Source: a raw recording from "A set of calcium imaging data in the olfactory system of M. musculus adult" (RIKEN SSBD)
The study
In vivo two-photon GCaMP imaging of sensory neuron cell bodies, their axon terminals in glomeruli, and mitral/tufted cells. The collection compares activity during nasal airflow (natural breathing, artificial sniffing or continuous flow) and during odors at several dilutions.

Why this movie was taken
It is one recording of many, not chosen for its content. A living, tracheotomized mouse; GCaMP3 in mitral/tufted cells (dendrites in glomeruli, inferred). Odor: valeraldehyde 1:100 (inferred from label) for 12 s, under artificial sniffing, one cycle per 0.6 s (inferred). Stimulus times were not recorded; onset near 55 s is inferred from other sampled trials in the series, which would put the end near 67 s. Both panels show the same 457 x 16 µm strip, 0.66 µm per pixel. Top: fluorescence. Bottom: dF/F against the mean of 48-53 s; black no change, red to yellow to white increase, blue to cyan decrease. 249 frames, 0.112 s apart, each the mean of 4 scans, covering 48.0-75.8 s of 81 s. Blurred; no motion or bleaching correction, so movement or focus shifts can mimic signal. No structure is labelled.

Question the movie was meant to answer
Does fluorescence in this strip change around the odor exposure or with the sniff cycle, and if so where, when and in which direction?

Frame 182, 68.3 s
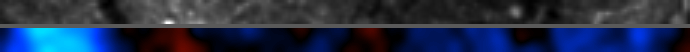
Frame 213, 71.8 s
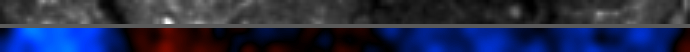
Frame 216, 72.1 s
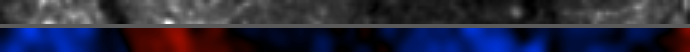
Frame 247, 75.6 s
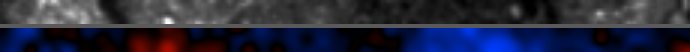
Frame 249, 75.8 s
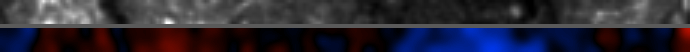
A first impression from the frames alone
Undershoot deepens for 8 s instead of recovering, with the sniff pulse almost gone. After odor these dendrites go from about -10% to -12 to -18%, deepest in the half that had been most excited, while the suppressed neuropil recovers. Calcium clearance cannot produce an undershoot, and fading adaptation should shrink it. Candidates are prolonged sensory adaptation, afterhyperpolarization, or calcium-driven lasting inhibition. Earlier notes report the undershoot in repeats, but its deepening could include focus drift over dim tissue.

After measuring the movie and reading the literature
Strongly odor-driven dendrites nearly lose their sniff pulse afterwards
In 4 of 4 repeats from one strip of mouse olfactory bulb, the dendrites most excited by a 12-second strong smell afterwards stayed dimmer than before and almost stopped pulsing with each artificial sniff until the film ended about 8 seconds later, while neighbouring regions kept or regained their pulse; why is not known.

Not testable here, and needed for any mechanism: sensory-axon calcium, an odor-free trial, a reference channel, axial focus, sniffing switched off, and a longer record. Everything below concerns one zone of one field, in four repeats.

Before odor, most of this strip of olfactory bulb pulses with the artificial sniff. Valeraldehyde strongly excites zone D, moderately excites its flanks, and, after a brief rise, suppresses a region on the left (A). After the odor, D drops within 2-3 s below its earlier level and does not recover by the end of the excerpt: 56 of 56 columns in 4 movies, -11 to -18% in the main movie. Its sniff pulse almost disappears: 42 of 56 columns are indistinguishable from noise, 14 keep a weak pulse. The gray panel shows the same without colour decoding. Neighbours pulse on (C 31 of 32 columns, E 28 of 28, B 12 of 12), so the sniffing device did not stop.

The first reader's 'deepens for 8 s' holds only weakly: D3 drifts down clearly in 2 of 4 movies. 'Deepest where most excited' holds between zones, but within D depth follows pre-odor sniff amplitude better.

The best reading is that sniffing itself keeps calcium raised and that D has lost most of that support. A offers a comparison: silenced, it has a similar floor relative to its pulse, and baseline and pulse return together. Limits: depth and pulse loss agree strongly between zones but weakly within D (rho 0.33-0.48); E undershoots in 27 of 28 columns with its pulse kept; and a steep indicator would shrink pulses whenever calcium falls, so the joint loss does not show direction of cause. Lost pulses could explain most, not all, of the fall.

Adaptation of the most driven sensory neurons is the leading but untested cause. D's odor pulses stayed large until offset, which speaks against it unless airflow drive is much weaker than odor drive. Lasting bulb inhibition and postsynaptic afterhyperpolarization remain open. A focus artefact is unlikely, though lateral shifts of up to 0.65 pixel and changed local pattern were measured and could underlie the late drift.

Averaging cannot erase a pulse that it preserves next door, but the chosen baseline defines zero during sniffing, and the excerpt hides recovery.

The likely source paper could not be opened. Nearest opened work shows odor responses reduced for minutes after a long odor and airflow sustaining resting glomerular calcium. What is left as new is the zone-specific loss of sniff pulse and baseline after odor. The deciding test is axon imaging for a minute after offset, with sniffing off and on.

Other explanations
Lasting inhibition within the bulb, possibly calcium-driven: about 22%. For: A can be silenced to a flat floor. Against: A recovers within about 7 s, D does not.
Postsynaptic afterhyperpolarization or channel inactivation in M/T dendrites: about 14%. For: depth follows odor response across zones. Against: no decay is seen in 8 s, but the excerpt is short.
Focus shift, movement, changed tissue: about 8%. For: shifts up to 0.65 px, local image correlation falls to 0.88-0.96 after odor, z untestable, and the late drift in movies 12 and 13 could be this. Against: 4/4 repeats at odor offset, vessel strip changes only 0 to -3%, B rises 3-7%, and the pulse is lost beyond local dimming.
Bleaching or indicator kinetics: about 2%. Against: neighbour rises, pulse is lost, slow unbinding would leave signal above baseline.
Other or mixed: about 6%.
Excluded: artificial sniffing stopping, since neighbouring zones pulse throughout.
Processing: averaging 4 scans (0.112 s) cannot erase a 0.6 s pulse that the same averaging keeps in C, E and B; colour inversion is not responsible because the gray panel agrees. Choosing 48-53 s as zero does define the undershoot relative to sniff-driven activity. Excerpting hides recovery.

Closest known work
Nearest, PMC4585128 (opened): M/T GCaMP2, 30 s odor lowers later glomerular odor responses for minutes, attributed to peripheral adaptation. Same: lasting loss after long odor. Left as new: loss of the odor-free sniff pulse with a baseline undershoot, confined to the most excited zone.
PMC7198493 (opened): mechanical puffs or repeated odor silence OMP-null sensory neurons; mechanical firing depends on cAMP; with PDE inhibition heterozygotes recover over tens of seconds. Same: silencing of a shared odor/airflow pathway. Differs: slices, mutant or drugged cells; wild type recovered swiftly, which counts against direct transfer.
PMC13116878 (opened): airflow-evoked sensory spiking helps sustain resting glomerular calcium; nostril plug lowers it. Differs: no post-odor loss in passages read.
PMC8059884 (opened): suppressed M/T calcium usually accompanies reduced glutamate; OSN adaptation is one proposed cause. Differs: suppression during short odors.
PMC5951802 (opened): habituation in long odor; its bleaching fit used post-odor trace, which could hide an undershoot.
Opened, passages read show no match: PMC3610170 (18), PMC8275716 (19), PMC6397952 (24), PMC8369031 (29, 32), PMC3578271 (35).

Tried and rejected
No frame pair was identical (minimum frame difference 3.8 gray levels) and clipping was about 0.1% or less. Airflow stop and lateral drift rejected. Two-exponential fits hit their 40 s bound in movie 13, so no slow constant is given. Gray baseline changes (-23 to -52% in D) were not taken as true dF/F because display black level is unknown. My first version's claims of complete pulse loss and of a within-zone depth/loss law were dropped after; its statement that depth does not follow excitation was narrowed to within D. A registration script failed and was rerun. Searches ran out.

